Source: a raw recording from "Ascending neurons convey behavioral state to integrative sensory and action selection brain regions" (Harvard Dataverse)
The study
The authors screened Drosophila driver lines labelling small sets of ascending neurons, which run from the ventral nerve cord to the brain, imaging their axons by two-photon microscopy while tethered flies behaved on a ball.

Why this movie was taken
One video represents each of 50 lines; different lines label different neurons and are not controls for each other. Adult female, SS45605 split-Gal4 > OpGCaMP6f, tdTomato. Top (grey): side camera, fly facing right, scale unknown. Bottom: simultaneous cross-section of the neck connective; cyan = OpGCaMP6f (calcium), red = tdTomato (activity-independent), whitish = both. White outlines and magenta numbers are burned-in axon ROI marks and may hide signal. About 0.14 µm/pixel horizontally. 300 frames at 30 frames/s (0–9.97 s, seconds 121–131 of a 150 s video); the two-photon image updates only about 4.3 times/s. No CO2 puff is recorded. The window was picked automatically from fluorescence traces. The rendering is noisy, compressed and not dF/F, so small changes may be invisible; black or warped margins are probably padding or motion correction.

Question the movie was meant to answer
What does the fly do, and does fluorescence in the marked axons change with its behaviour?

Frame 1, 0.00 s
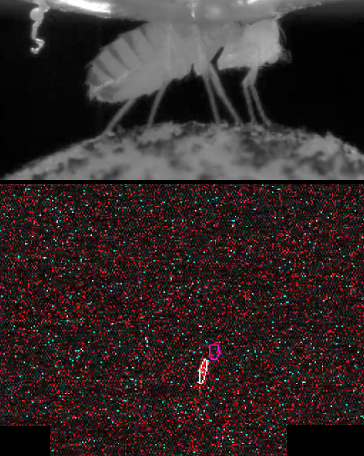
The system is the ascending pathway by which the ventral nerve cord, the fly's leg and body motor centre, reports to the brain. Ascending neurons have cell bodies and dendrites in the cord and send axons through the neck connective, which is imaged here in cross-section. Work on other ascending neurons shows that many signal behavioural states such as walking, resting or grooming, and fewer track individual leg movements. When these axons fire, calcium enters through voltage-gated channels, binds OpGCaMP6f and brightens it. tdTomato ignores calcium, so it shows where the axon is and reveals tissue movement that could mimic activity. The experiment asks whether this line's axon signal follows what the tethered fly does on the ball.

At this moment the fly appears to be standing: its visible legs reach down to the ball, with no leg evidently raised to step or groom and no obvious proboscis extension. One frame cannot exclude slow walking. The single marked axon profile, labelled 0, contains concentrated tdTomato but little OpGCaMP6f above the scattered noise. The axon is therefore in the imaging plane and probably at low calcium, although its outline and the weak signal could hide modest activity.

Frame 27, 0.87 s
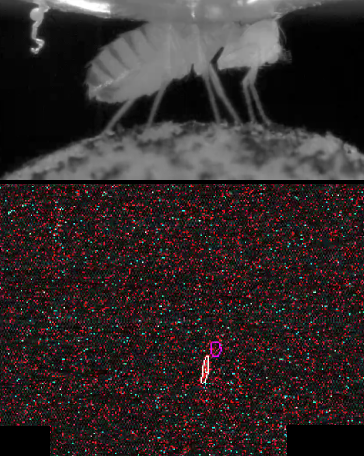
The fly stands with its feet planted, but not motionless: the ball dips and rises about three times a second, and the legs bend and straighten slightly with it while the head and abdomen stay still. Each dip is less than the thickness of a leg segment. The ball does not turn and no foot steps, so this is not slow walking. The legs may be pressing the ball rhythmically, or the ball may be bobbing on its air cushion and moving the legs passively; this view cannot separate the two. Either way the leg joints are being moved, and in other work the fly's femoral chordotonal organ reports such tibia position and movement to the nerve cord (PMC7752136).

Axon 0 shows no calcium response to this. OpGCaMP6f inside it stays low, with no build-up over successive dips, while tdTomato fills the profile, so lost focus does not explain the low signal. The profile's slight shift and narrowing probably reflect small tissue movements or their correction. This gives a low-calcium baseline during planted standing with rhythmic leg loading, though weak firing could be lost in the noise.

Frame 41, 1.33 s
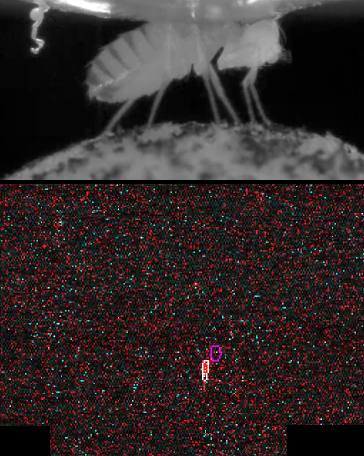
The fly keeps its footholds while the ball and legs go on bobbing about three times a second, and axon 0 still shows no clear calcium response. No foot steps and the ball does not turn, so the motor system is maintaining posture, either driving or resisting this small rhythm. OpGCaMP6f appears in only a few isolated pixels inside the profile, little more than the scatter around it, so the low baseline now spans more than a second of rhythmic loading of the legs.

The axon's cross-section does change: the tdTomato becomes more compact and shifts slightly, with a thin streak of it extending past the outline. Because tdTomato does not respond to calcium, this is not evidence of firing. The connective may be shifting inside the neck, perhaps moved by hemolymph, small neck-muscle contractions or the same bobbing, but residual motion-correction warping could produce the same change. Any later OpGCaMP6f rise would therefore need to exceed what such displacement does to tdTomato.

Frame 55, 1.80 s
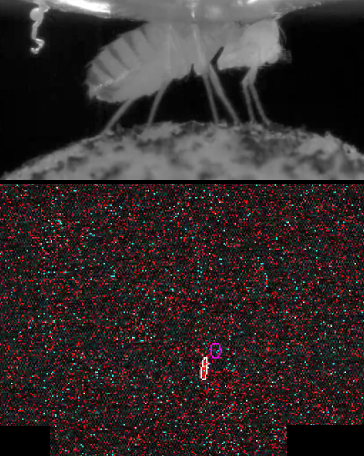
The fly still stands with the ball bobbing about three times a second under its feet, and axon 0 gives no calcium response that stands out from noise. The dips are now slightly larger than at the start. At about 1.6 s one middle-leg foot edges backward a little without lifting, while the other visible legs keep their footholds; it may be slipping as the ball moves or beginning an adjustment. Only isolated OpGCaMP6f pixels lie in or beside the axon, as they do across the rest of the connective, while tdTomato continues to fill the profile.

The axon profile is slightly tilted, and the tdTomato streak that ran past its outline is gone. Its shape changes between successive two-photon images, so the streak was more likely noise or brief warping than a lasting displacement of the connective. Passive or active joint movement at this small size evidently does not raise this axon's calcium detectably; a larger action, or a change of state, would be a stronger test.

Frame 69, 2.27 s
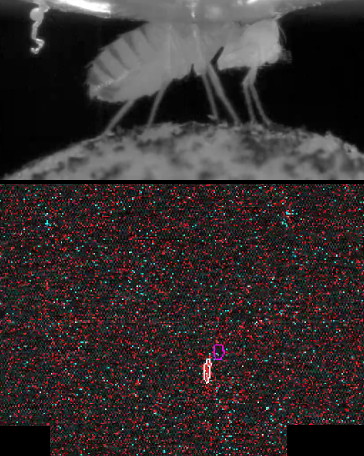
The nerve cord motor circuits now adjust one leg on top of the continuing rhythm: from about 1.8 s the foot of one middle leg peels up at its tip, the leg shifts backward at 2.1 s, and by 2.27 s the foot is clear of the ball. The other visible legs keep their footholds and still move with the ball, which goes on dipping about three times a second without clearly turning. No other leg follows with a step, so this is more likely a repositioning of one foot, or the very start of a movement, than walking. The tip of the abdomen also draws slightly forward, perhaps part of the same postural shift.

Axon 0 gives no convincing response yet. A few pixels within it combine OpGCaMP6f with tdTomato in the latest two-photon image, slightly more than before, but one noisy image cannot separate this from chance. The small leg movement is a weak test: the neuron may ignore single-leg adjustments or belong to another leg's circuit, and OpGCaMP6f brightens over tens to hundreds of milliseconds, so a response could still follow.

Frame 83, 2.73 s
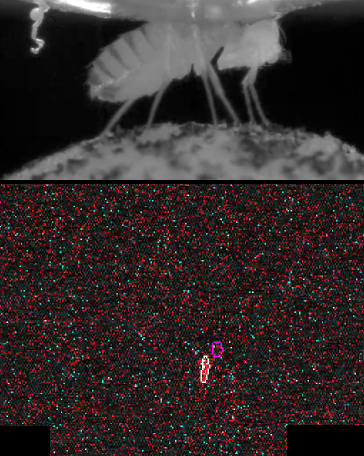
The fly completes the foot adjustment and returns to standing on the still-bobbing ball. The lifted middle-leg foot touches down by about 2.4 s and is settled on the ball by 2.5–2.6 s, with the lower leg straighter. No other leg steps and the ball does not clearly turn, which favours a single-leg correction over the start of walking; its regular dips, about three to four a second, go on unchanged. Leg sensory neurons probably report the foot's contact and changing load to the nerve cord, where local circuits can adjust one leg without recruiting the walking rhythm.

Axon 0 shows no convincing calcium response in the two-photon images after this movement. A few OpGCaMP6f pixels lie within the tdTomato-labelled profile, but they do not build into a sustained rise and similar pixels are scattered outside it. The lift and replacement of one foot therefore did not detectably drive this axon, although a brief, weak response could be missed at this noise level. Whether walking or another whole-body action engages it remains untested.

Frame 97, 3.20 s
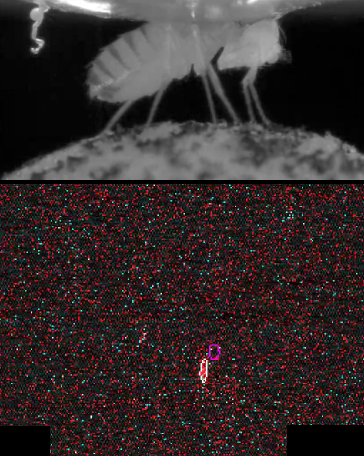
The same middle leg is adjusted again: its foot peels up from about 2.9 s, barely clears the ball near 3.05 s and is down by 3.2 s. The other visible feet stay planted, and the ball keeps dipping about three to four times a second. Two lifts of one foot less than a second apart, with no step by any other leg, still look like local correction, perhaps of a foothold disturbed by the moving ball, and not like walking.

Axon 0 shows no clear calcium response. About 0.7 s has passed since the first lift ended, long enough for OpGCaMP6f to report a substantial burst of firing, so a delayed response to that lift is unlikely; the second is too recent to judge. tdTomato fills the axon profile more densely than at 2.73 s, with only a slight paling inside it and no comparable rise in OpGCaMP6f, which fits the axon sitting better in the imaging plane, or noise. A faint OpGCaMP6f cluster recurs beside the axon, outside the marked profile, in successive two-photon images. It may be another weakly labelled process or autofluorescent tissue, but it shows no link to behaviour.

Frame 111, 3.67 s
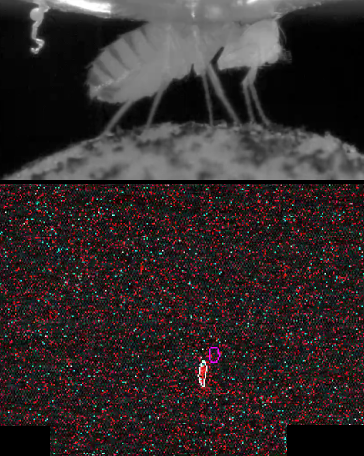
The adjusted middle leg now settles into a new stance: between about 3.3 and 3.65 s its foot moves gradually backward and its lower leg becomes more upright. No lift is resolved in this interval, so the foot may slide or roll on the ball. The other visible legs keep their footholds and the ball goes on dipping about three to four times a second without clearly turning, so local control of one leg again explains this better than the walking rhythm does.

Axon 0 shows no convincing calcium response. A few OpGCaMP6f pixels lie near the ends of its profile, but tdTomato dominates the middle, and the profile has begun to shift slightly sideways, which points to tissue movement or its correction. The second foot lift is now about half a second past without a detectable rise, though the slower leg movement is too recent to exclude a delayed one. The OpGCaMP6f cluster outside the axon is no longer distinct in the latest image, which weakens the earlier suggestion of a second labelled process, although it may have shifted out of the plane.

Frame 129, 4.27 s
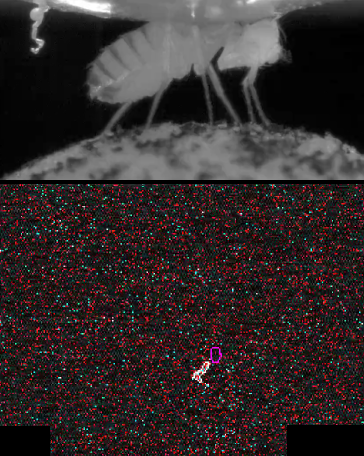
The fly's state changes here: the rhythmic dipping of the ball and legs fades almost completely, and axon 0's calcium rises. The last full dip is at 3.8 s; by about 4.1 s the ball is nearly still, although all feet remain planted, and the abdomen has begun to sink slightly. In the two-photon image shown from 3.83 s OpGCaMP6f inside the axon is still low. In the next, from 4.07 s, it is roughly three times its earlier level above background, while tdTomato is no brighter and the surrounding scatter has hardly changed. That favours calcium entry during firing over better focus.

One caution applies: the profile is now abruptly bent and slanted, so its outline covers much of it and may add to the pale signal. An axon cannot remodel that fast, so the connective was probably displaced or the image warped. If the next images restore the profile and the signal stays, firing is the better reading. The neuron might respond to the switch into stillness, to the abdominal movement or, late, to the leg's new position; the timing alone cannot choose between them.

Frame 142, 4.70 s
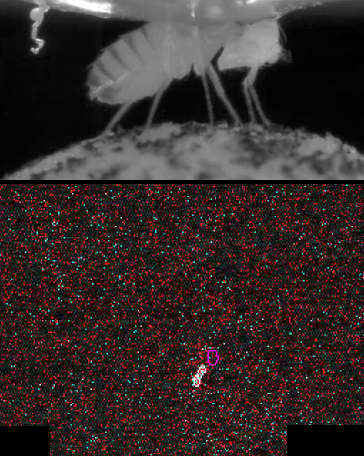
Axon 0 is now clearly brighter in OpGCaMP6f while the fly stands still. The bent profile has been replaced by short, compact, slightly tilted ones in the images from 4.30 and 4.53 s, and the calcium signal inside them is three to four times its level above background during the bobbing. The return of a compact shape makes outline bleed a poor explanation, and tdTomato has not brightened with it, so a real calcium rise lasting more than half a second is the best reading.

All visible legs keep their footholds, and the ball has almost stopped moving. The abdomen, however, sinks more clearly from about 4.4 s. The axon could therefore be reporting the quiet state itself, as some ascending neurons might, or a change in abdominal posture or muscle tone. The earlier foot lifts are less likely causes, because about a second or more passed after each without a rise. The axon also lies farther to one side than before, so the connective is probably being displaced within the neck, perhaps by the same body movement.

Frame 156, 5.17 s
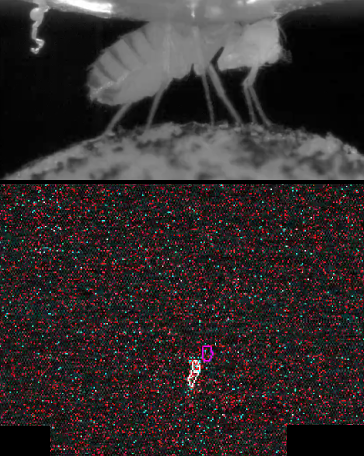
The fly stands still while its abdomen sinks, and axon 0 stays raised in calcium. The abdomen drops fastest between about 4.5 and 5.0 s, and the leg segments shift very slightly as if the stance is being eased, but every visible foot keeps its hold and the ball does not bob. This could be a change in abdominal muscle tone or hemolymph pressure, or a settling posture after the rhythm ended.

OpGCaMP6f inside the axon in the images from 4.77 and 5.00 s is lower than at 4.53 s but still well over twice its earlier level above background, with tdTomato no brighter. In the 5.00 s image several OpGCaMP6f pixels also gather at and just above the axon's upper end, outside the outline; those may be chance or imperfect outlining, but the signal within the profile does not depend on them.

The axon has now moved about 1.4 µm to one side of its starting position, roughly its own width. The displacement accompanies the calcium rise and the abdominal movement, so tissue movement remains a possible contributor, though the steady tdTomato argues against it as the main cause.

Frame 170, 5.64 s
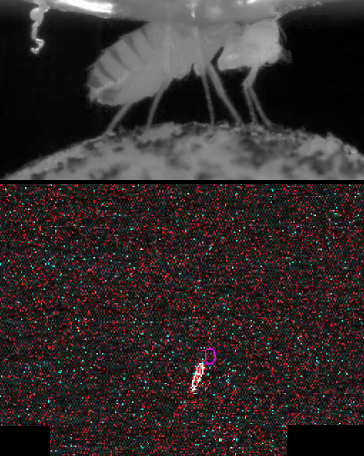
Axon 0 remains raised in calcium more than a second after the ball and legs became still. OpGCaMP6f is mixed through the tdTomato-labelled profile in the images from 5.23 and 5.47 s, at nearly three times its level above background during the bobbing. tdTomato runs through most of the profile at about its usual brightness, so better focus does not explain the rise. With GCaMP6f's fast decay, a signal this long suggests continued or repeated firing, not one brief burst.

The visible legs keep their footholds and the ball does not bob or turn, so no step or leg adjustment accompanies this activity. The abdomen keeps sinking, more slowly. Sustained calcium during quiet standing fits a neuron that signals rest or a held posture, but the moving abdomen is an equally good candidate.

The OpGCaMP6f cluster just outside the axon's upper end has largely gone. A loose group of OpGCaMP6f pixels lies beside the axon, but with no matching tdTomato profile it cannot be assigned to another active neuron.

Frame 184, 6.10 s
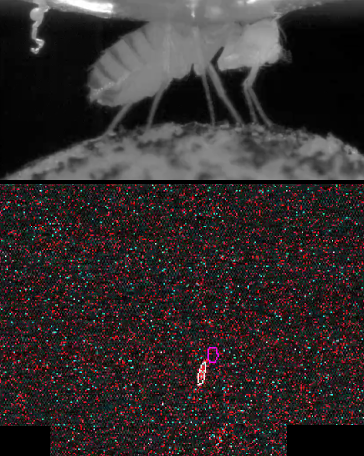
Axon 0's calcium now falls back. OpGCaMP6f is still clearly raised in the image from 5.70 s, but in the one from 5.94 s only two or three such pixels lie in the middle of the profile and the signal is close to its early level. tdTomato still fills much of the profile in both, so the axon has not left the imaging plane, and the fall is probably a drop in firing. The episode has lasted a little under two seconds.

The fly itself does nothing new to match: its visible feet stay planted and the ball stays almost still, while the abdomen continues to sink slowly. Stillness therefore outlasts the calcium. If the neuron reports rest, it seems to signal the entry into rest more strongly than its continuation; if it reports abdominal movement, it does so most while that movement is fastest.

The axon's profile is also returning sideways toward its starting place and becoming more upright. Because displacement and calcium decline together, part of the change could come from tissue movement, although tdTomato does not follow it.

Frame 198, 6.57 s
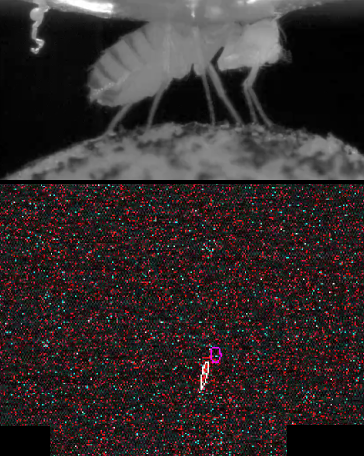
The fly rests on planted feet and axon 0 is at or only slightly above its early calcium level. The visible legs hold their footholds and the ball neither bobs nor clearly turns; the abdomen has almost finished sinking. Continued stillness without raised calcium argues against a neuron that simply stays active throughout rest.

In the two-photon image present from 6.40 s, tdTomato runs along most of a longer, narrower axon profile, with little OpGCaMP6f inside it. The axon is back at its original sideways position and still in the imaging plane. A short, straight tdTomato streak lies just beyond its upper end, much like the one at 1.33 s. Its return without calcium signal again suggests slight tissue movement or warping rather than a branch.

A small, loose group of OpGCaMP6f and mixed-label pixels appears farther from the axon. It is confined to this one image, so it could be noise or tissue briefly entering the plane, and cannot be read as another neuron firing.

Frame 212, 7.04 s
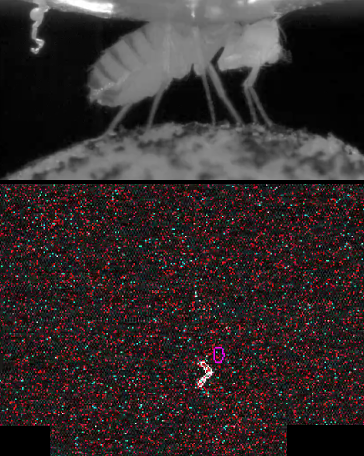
The fly makes one small movement out of rest: between about 6.57 and 6.75 s the forelegs shift slightly forward and the ball is nudged forward with them, toward the head, then holds. No foot is seen to lift and no other leg steps, so this is a brief stance adjustment, not walking.

Axon 0 may respond, but the evidence is weak. OpGCaMP6f inside it is only slightly above its early level in the image from 6.63 s and higher in the one from 6.87 s, just after the nudge. That second profile, however, is sharply bent, and its outline covers much of it. tdTomato persists in broken patches along the bend, and some of the pale signal in its arms probably belongs to the outline, so a calcium rise cannot be separated from it here.

A similar bend appeared at 4.07 s, also at a change in the fly's movement. This hints that small body movements do displace the connective, although warping and outlining of weak signal could produce the same shape.

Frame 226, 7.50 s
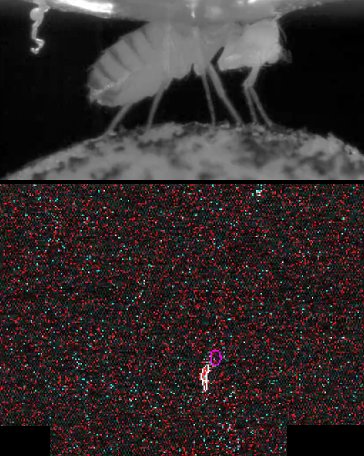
The fly is resting on planted feet again, and axon 0 seems to carry a modest calcium signal after the foreleg adjustment. The sharp bend is a shallower kink at 7.10 s and gone in the two-photon image present by 7.34 s. In that straighter profile OpGCaMP6f is still about two to two and a half times its early level above background, lower than at 4.5 s, with tdTomato at its usual brightness. Outline bleed explains this less well than it did for the bent profile. A weak response to the forelegs' movement is possible, but the line pattern within the outline makes this only moderately sure.

The visible legs keep their footholds and the ball does not move. Part of the surrounding tissue may be moving: a small patch of OpGCaMP6f and mixed signal at the far edge of the field lasts through two successive two-photon images, and a faint curved row of OpGCaMP6f pixels appears in the second. These are probably autofluorescent or weakly labelled tissue edges brought into the plane, and are not good evidence of another neuron firing.

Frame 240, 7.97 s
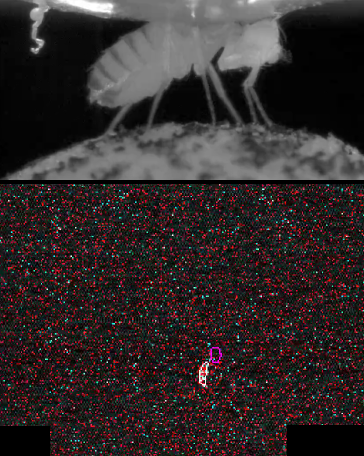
The fly keeps its resting stance, with all visible feet planted and the ball still, and axon 0 keeps a modest calcium signal. OpGCaMP6f within the profile in the images from 7.57 and 7.80 s remains about twice its early level above background, though below its peak near 4.5 s. tdTomato fills much of the upper half of the profile at about its usual brightness, so the axon is in the imaging plane.

Some of the pale pixels in the middle and lower parts are as bright as the outline and may belong to it, so the size of this rise is uncertain. No visible movement accompanies it. If it is real, it is either a slow tail from the foreleg adjustment about a second earlier or low, irregular firing during rest, which would mean that this neuron's quiet level is not the same as it was while the ball was bobbing.

The patch at the far edge of the field and the faint curved row have gone, which fits tissue passing briefly through the plane, or noise, rather than another neuron's sustained activity.

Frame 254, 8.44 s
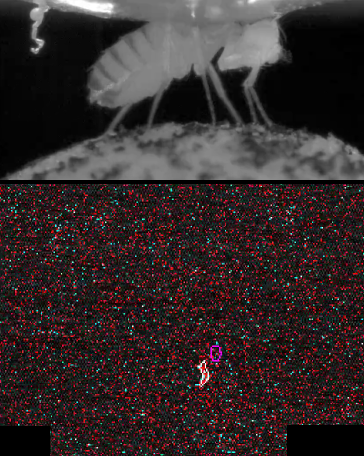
The fly remains at rest, and axon 0's modest calcium signal declines. All visible legs keep their footholds and the ball stays still. OpGCaMP6f is still mixed into the short, compact profile shown from 8.03 s, but in the longer, curved one from 8.27 s most of the interior holds tdTomato alone, and the signal is close to its early level. A few OpGCaMP6f pixels remain in the lower half, with others just outside the upper edge and lower tip, too sparse and scattered to show firing.

The fall happens without any visible change in the fly, as the larger fall near 5.9 s did. This fits calcium decaying after a bout of weak firing, but at this noise level a run of slightly brighter images could also be partly chance and outline. The change from compact to curved again fits neck-tissue displacement, warping or unstable outlining, not remodelling.

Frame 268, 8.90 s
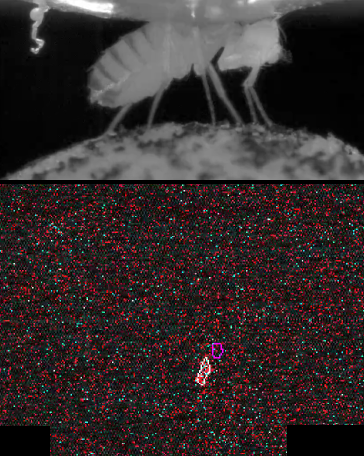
The fly stays at rest with all visible feet planted and the ball still, now about 5 s after the last middle-leg adjustment and 2 s after the foreleg nudge. Axon 0's calcium signal is at most slightly above its early level.

In the two-photon image present from 8.50 s, tdTomato dominates a tilted profile that is widest at its lower end, with little distinct OpGCaMP6f there. The next image, present from 8.74 s and repeated through 8.90 s, shows a broader profile with dense tdTomato at its lower end and several OpGCaMP6f pixels mixed with tdTomato in its middle and upper parts. These lie mostly inside the axon, but the loosely drawn outline crosses the same region. Neither image approaches the level seen just after the bobbing stopped, so weak firing remains possible and a strong response is not supported. Rest alone evidently does not hold this axon at high calcium.

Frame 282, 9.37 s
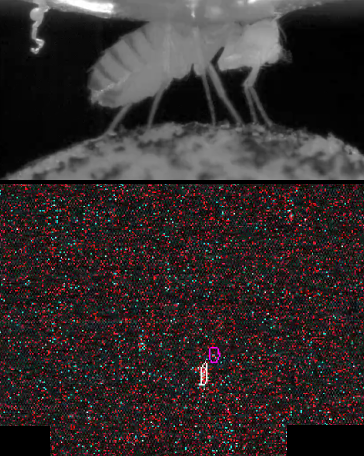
The fly is still resting on planted feet, and axon 0 shows another brief, uncertain hint of calcium. All visible legs keep their footholds and the ball does not turn, so more than 5.5 s have passed since the last middle-leg adjustment without walking.

In the upright profile shown from 8.97 s, tdTomato is densest in the lower half while OpGCaMP6f is mixed through the upper half, above its early level. In the image from 9.20 s, which repeats through 9.37 s, the profile is narrower, distinct OpGCaMP6f is scarcer and tdTomato still runs along the middle, so the axon is in the imaging plane. A few pale pixels lie close to the outline and are hard to assign.

A one-image rise without movement could be a short burst of firing or noise. It is unlike the larger rise after the bobbing stopped, which held through eight successive images. The mixed pixels just outside the profile are no evidence of firing in this axon.

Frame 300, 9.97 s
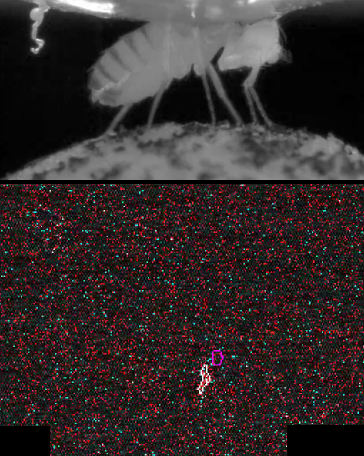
The fly ends the excerpt in quiet stance, with the visible feet planted, the ball still and the abdomen held low, lifting only slightly in the last few tenths of a second. Axon 0's calcium is modest at most: pale signal is mixed into a contorted profile from 9.43 s, where outline is hard to exclude, and is lower in the next two images.

The axon profile is three-armed by 9.74 s, then becomes a single wavy strip in the two-photon image present from 9.90 s. Real branches could not vanish that fast, so tissue displacement, warping or an outline following weak signal explains this better. tdTomato lies within both shapes. A few OpGCaMP6f pixels lie above the strip but outside it, so they do not show firing in this axon.

Across these 10 s, calcium was low while the ball and legs bobbed and one foot was adjusted, rose when the bobbing stopped and the abdomen began to sink, and then fell while the fly stayed still. Without walking or grooming, and with one such transition, the movie cannot show which of these changes the neuron reports.

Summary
Ascending neurons carry reports of ongoing behavioural state from the nerve cord through the neck to the brain (PMC9411199). Their firing admits calcium, which brightens OpGCaMP6f, while tdTomato shows where the axon lies regardless of activity.

For the first 4 s the fly stood on a ball that dipped about 3.4 times a second, its legs flexing with each small dip. One middle-leg foot lifted at about 2.1–2.4 s, again at 2.9–3.2 s, and then settled farther back by 3.65 s. Through all of this axon 0's calcium stayed low. After a last full dip at 3.8 s the ball became almost still, and the abdomen sank, mainly between 4.4 and 6.2 s. OpGCaMP6f inside the axon rose to about three times its earlier level above background in the image from 4.07 s, peaked near 4.5 s, stayed high through the image from 5.70 s and was near its early level by 5.94–6.40 s, with tdTomato no brighter. A small forward nudge by the forelegs at 6.57–6.75 s was followed by a weaker, less certain rise until about 8 s. The axon's abrupt shape changes are too fast for remodelling and reflect displacement, warping or unstable outlining. The kymograph's pale band mainly marks the axon's sideways shift across the sampled line, so it is not by itself evidence of firing.

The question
The fly stands throughout and never walks, grooms or extends its proboscis, but its state changes at about 4 s, and axon 0's fluorescence changes with it. Calcium is low in all eighteen images before 4 s, despite rhythmic leg loading and two foot lifts, and higher in all eight images from 4.07 to 5.70 s. The compact profiles at 4.30 and 4.53 s show that the outline is not the cause, and steady tdTomato argues against focus. The rise coincides, within one two-photon image, with the end of the bobbing and the start of the abdominal movement, so the movie cannot say which of them matters, or whether the link is causal, from one event. Calcium falls again while the fly remains still, so simple rest does not keep the axon active. The rendering is not dF/F, and the outline makes the later, smaller changes uncertain.

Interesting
1. The axon brightens as the bobbing of ball and legs stops, and dims about 2 s later without further leg movement. The neuron may signal entry into stillness, or be suppressed while the legs are rhythmically loaded. I am fairly sure of the rise, not of its cause. Averaging dF/F around many such stops over whole trials would test it.

2. The abdomen sinks while the calcium is high, fastest near 4.5–5 s. The neuron could instead report abdominal posture or muscle tone. I am sure of the sinking and moderately sure of its overlap with the calcium. Tracking the abdomen alongside dF/F, and moving it passively, would separate this from stillness.

3. The ball and legs bob together while head and abdomen stay still. The legs may be pushing rhythmically or the ball may be bobbing on its air cushion; a much fainter flicker of some feet at a similar rate after about 7 s leaves a rhythm generated by the fly possible. I am sure of the rhythm and unsure of its driver. In other work leg chordotonal neurons encode such joint movement (PMC7752136). Recording leg muscles, or shaking the ball at this rate, would test whether the axon is indifferent to it.

4. The axon moves sideways by about 1.4 µm from about 3.4 to 5 s and returns by 6.2 s, overlapping the calcium rise. In a published thoracic preparation of this kind the gut is removed (PMC6197219), so neck muscles or hemolymph pressure are likelier movers than gut, if that holds for this fly. I am fairly sure of the displacement, but motion correction could contribute. Raw tdTomato images would show whether it adds to the OpGCaMP6f change.

